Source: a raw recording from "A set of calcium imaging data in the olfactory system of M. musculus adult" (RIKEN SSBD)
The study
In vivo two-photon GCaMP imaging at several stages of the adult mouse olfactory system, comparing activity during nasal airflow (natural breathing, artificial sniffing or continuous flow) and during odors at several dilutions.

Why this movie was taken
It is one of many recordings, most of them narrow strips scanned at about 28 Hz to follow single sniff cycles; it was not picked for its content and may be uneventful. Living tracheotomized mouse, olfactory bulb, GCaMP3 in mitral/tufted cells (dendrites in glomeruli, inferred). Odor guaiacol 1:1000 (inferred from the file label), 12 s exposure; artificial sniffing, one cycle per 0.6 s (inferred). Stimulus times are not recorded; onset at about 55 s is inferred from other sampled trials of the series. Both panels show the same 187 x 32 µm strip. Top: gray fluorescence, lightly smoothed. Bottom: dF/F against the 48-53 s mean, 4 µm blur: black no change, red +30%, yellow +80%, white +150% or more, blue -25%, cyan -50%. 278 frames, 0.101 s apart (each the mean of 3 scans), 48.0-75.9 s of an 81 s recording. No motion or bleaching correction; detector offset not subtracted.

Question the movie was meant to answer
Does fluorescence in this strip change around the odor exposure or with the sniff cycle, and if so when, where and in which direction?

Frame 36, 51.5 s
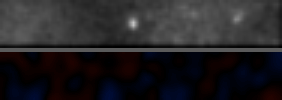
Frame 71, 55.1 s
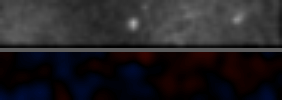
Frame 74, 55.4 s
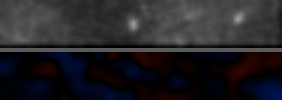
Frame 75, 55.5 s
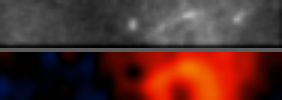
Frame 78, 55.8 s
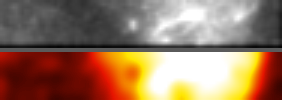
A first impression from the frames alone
Odor reverses the sniff-phase order of two neighbouring glomeruli. Frames and notes: with airflow alone the second glomerulus's ripple follows the first by about 0.1 s; during odor it peaks about 0.15-0.2 s before the first and falls as the first rises, and it still peaks slightly earlier at the end. The notes say repeat trials agree. Established: sniff phase differs between glomeruli and depends on receptor latency and inhibition. Inference: the sign change means mechanical and odor drive do not share one fixed delay per glomerulus. Because the cycle is 0.6 s, a lead of 0.15-0.2 s cannot be told from a lag of about 0.4-0.45 s. The second could therefore have become very late, or be cut short by inhibition after the first's burst. The whole-response order (first much earlier) and the within-sniff order may be opposite.

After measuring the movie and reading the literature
Odor reverses the timing of neighbouring glomeruli
In four of four repeat trials from one strip of mouse olfactory bulb, two neighbouring smell-processing units that ripple with each artificial sniff swap their apparent peak order during guaiacol, probably because one responds much later in the sniff; the cause is untested and the effect fits what the study was probably designed to measure.

What could not be tested comes first: the movies have no sniff trace, no omitted sniff, no unbinned data, no receptor imaging and no drug, and all four are repeats of one strip with one odor. The reversal below is measured; its cause is not.

In the olfactory bulb each glomerulus gathers the input of one receptor type, and its mitral/tufted cells carry the output. Here two neighbouring glomeruli were imaged while air was drawn through the nose every 0.6 s. The first reader claimed that with airflow alone the left glomerulus (B) follows the right one (A), and that guaiacol reverses this.

It does, in 4 of 4 movies. B peaks after A in 23 of 23 two-sniff blocks before odor and in none of 20 late in the odor period or 21 afterwards. B is 73-119 ms later before odor and 144-181 ms earlier during it, with fit errors of 6-22 ms. Peak to peak the lead is only about one frame, and in movie 30 B is first for 75% of peaks; three pre-odor blocks are near zero. Motion and leaking light are too small, and leakage would work against the effect. A simulated constant lag survives the averaging, display coding and B's ramp without changing sign.

Because the cycle repeats, a lead of 0.18 s equals a lag of 0.42 s. The lag is favoured. In windows lying wholly after odor onset, B's delay builds from 141-259 ms to 383-462 ms over about five seconds in all four movies. B also starts 1.6-2.0 s after A and climbs while A falls. If the sniff clock ran on undisturbed, A moved earlier and B later in 4 of 4, though the clock's uncertainty leaves A's advance anywhere from 27 to 177 ms. So A is probably first both within a sniff and overall.

This supports the first reader's inference, for this pair, that airflow and odor drive do not share one fixed delay per glomerulus. Slow receptor input and inhibition by A on each sniff remain about equally likely reasons for B's lateness.

The nearest paper opened, PMC8059884, states that receptor inputs have glomerulus- and odorant-specific inhalation latencies. The likely source, Iwata, Kiyonari and Imai 2017, 'Mechanosensory-based phase coding of odor identity in the olfactory bulb', is cited there but could not be opened. From memory its main claim is that odors shift the phase of airflow-driven oscillations, and the file name suggests its Figure 5/S5. What is left is one clear pair with probable opposite shifts, which that paper may already plot.

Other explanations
1. B truly leads A early in the sniff (about 15-20%). For: lag is only defined modulo 0.6 s; no sniff was omitted. Against: the lag builds up through half a cycle in post-onset-only windows, 4/4; B starts 1.6-2.0 s later.
2. Inhibition triggered by A carves B's ripple (about 40% as main cause of B's phase, compatible with the main reading). For: B falls or stalls at A's upstroke; B surges and loses ripple near odor offset, by eye. Against: B keeps its phase after offset; no pharmacology.
3. Receptor latency alone (about 40%). For: B's slow onset. Not testable here.
4. Motion, leakage, saturation, binning or display coding (under 3%). Against; a simulated constant +100 ms lag stays positive (+74 to +111 ms) after 3-scan averaging, 8-bit gamma coding, a B ramp and up to 15% leakage.
5. Odor valve resets the sniff clock (under 5% for the reversal). A shift common to both glomeruli cannot change B minus A; it could, however, falsify the separate directions of A and B.

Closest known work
Nearest opened: PMC8059884 (passages). Same: sensory drive to glomeruli has glomerulus- and odorant-specific latency relative to inhalation (citing Iwata 2017). Different: glutamate imaging, slow artificial inhalation, no airflow-versus-odor comparison in the passages read. What is left: one pair whose airflow order reverses with odor, with probable opposite shifts.
- Iwata et al. 2017 (no PMC id found, not opened): by title and recall the same phenomenon, probably the same recordings; could contain all of this.
- PMC6597857 (passages opened): mitral/tufted inhalation latencies are more diverse than sensory input, with feedforward inhibition suggested for late ones; single inhalations, no airflow baseline.
- PMC8691435 (passages opened): honey bee; cites Iwata as showing mechanosensitivity enhances the temporal odor code.
- PMC3610170 (passages opened): sniff-modulated mitral/tufted calcium; no such comparison in the passages read.
- PMC6325545 (passages opened): sniff-locked odor timing of mitral/tufted spikes; no airflow/odor phase pair in the passages read. PMC12236928 (opened, no match to the search words).

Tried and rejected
- Tissue motion: too small.
- Out-of-focus light from A: bounded and subtracted; reversal grows.
- ROI choice: five B regions agree.
- Averaging, display coding and B's ramp: simulated; shift a constant +100 ms lag by at most 26 ms and never flip it.
- Wrong clock frequency: four fixed values and per-movie 95% ranges; directions unchanged, sizes vary widely.
- Transition windows spanning onset: replaced by windows wholly after onset.
- Strip between the glomeruli: not used as a third unit, its odor phase is a varying mixture.
- Not possible here: unbinned 28 Hz phase, single omitted sniff, receptor imaging, GABA block, other odors.

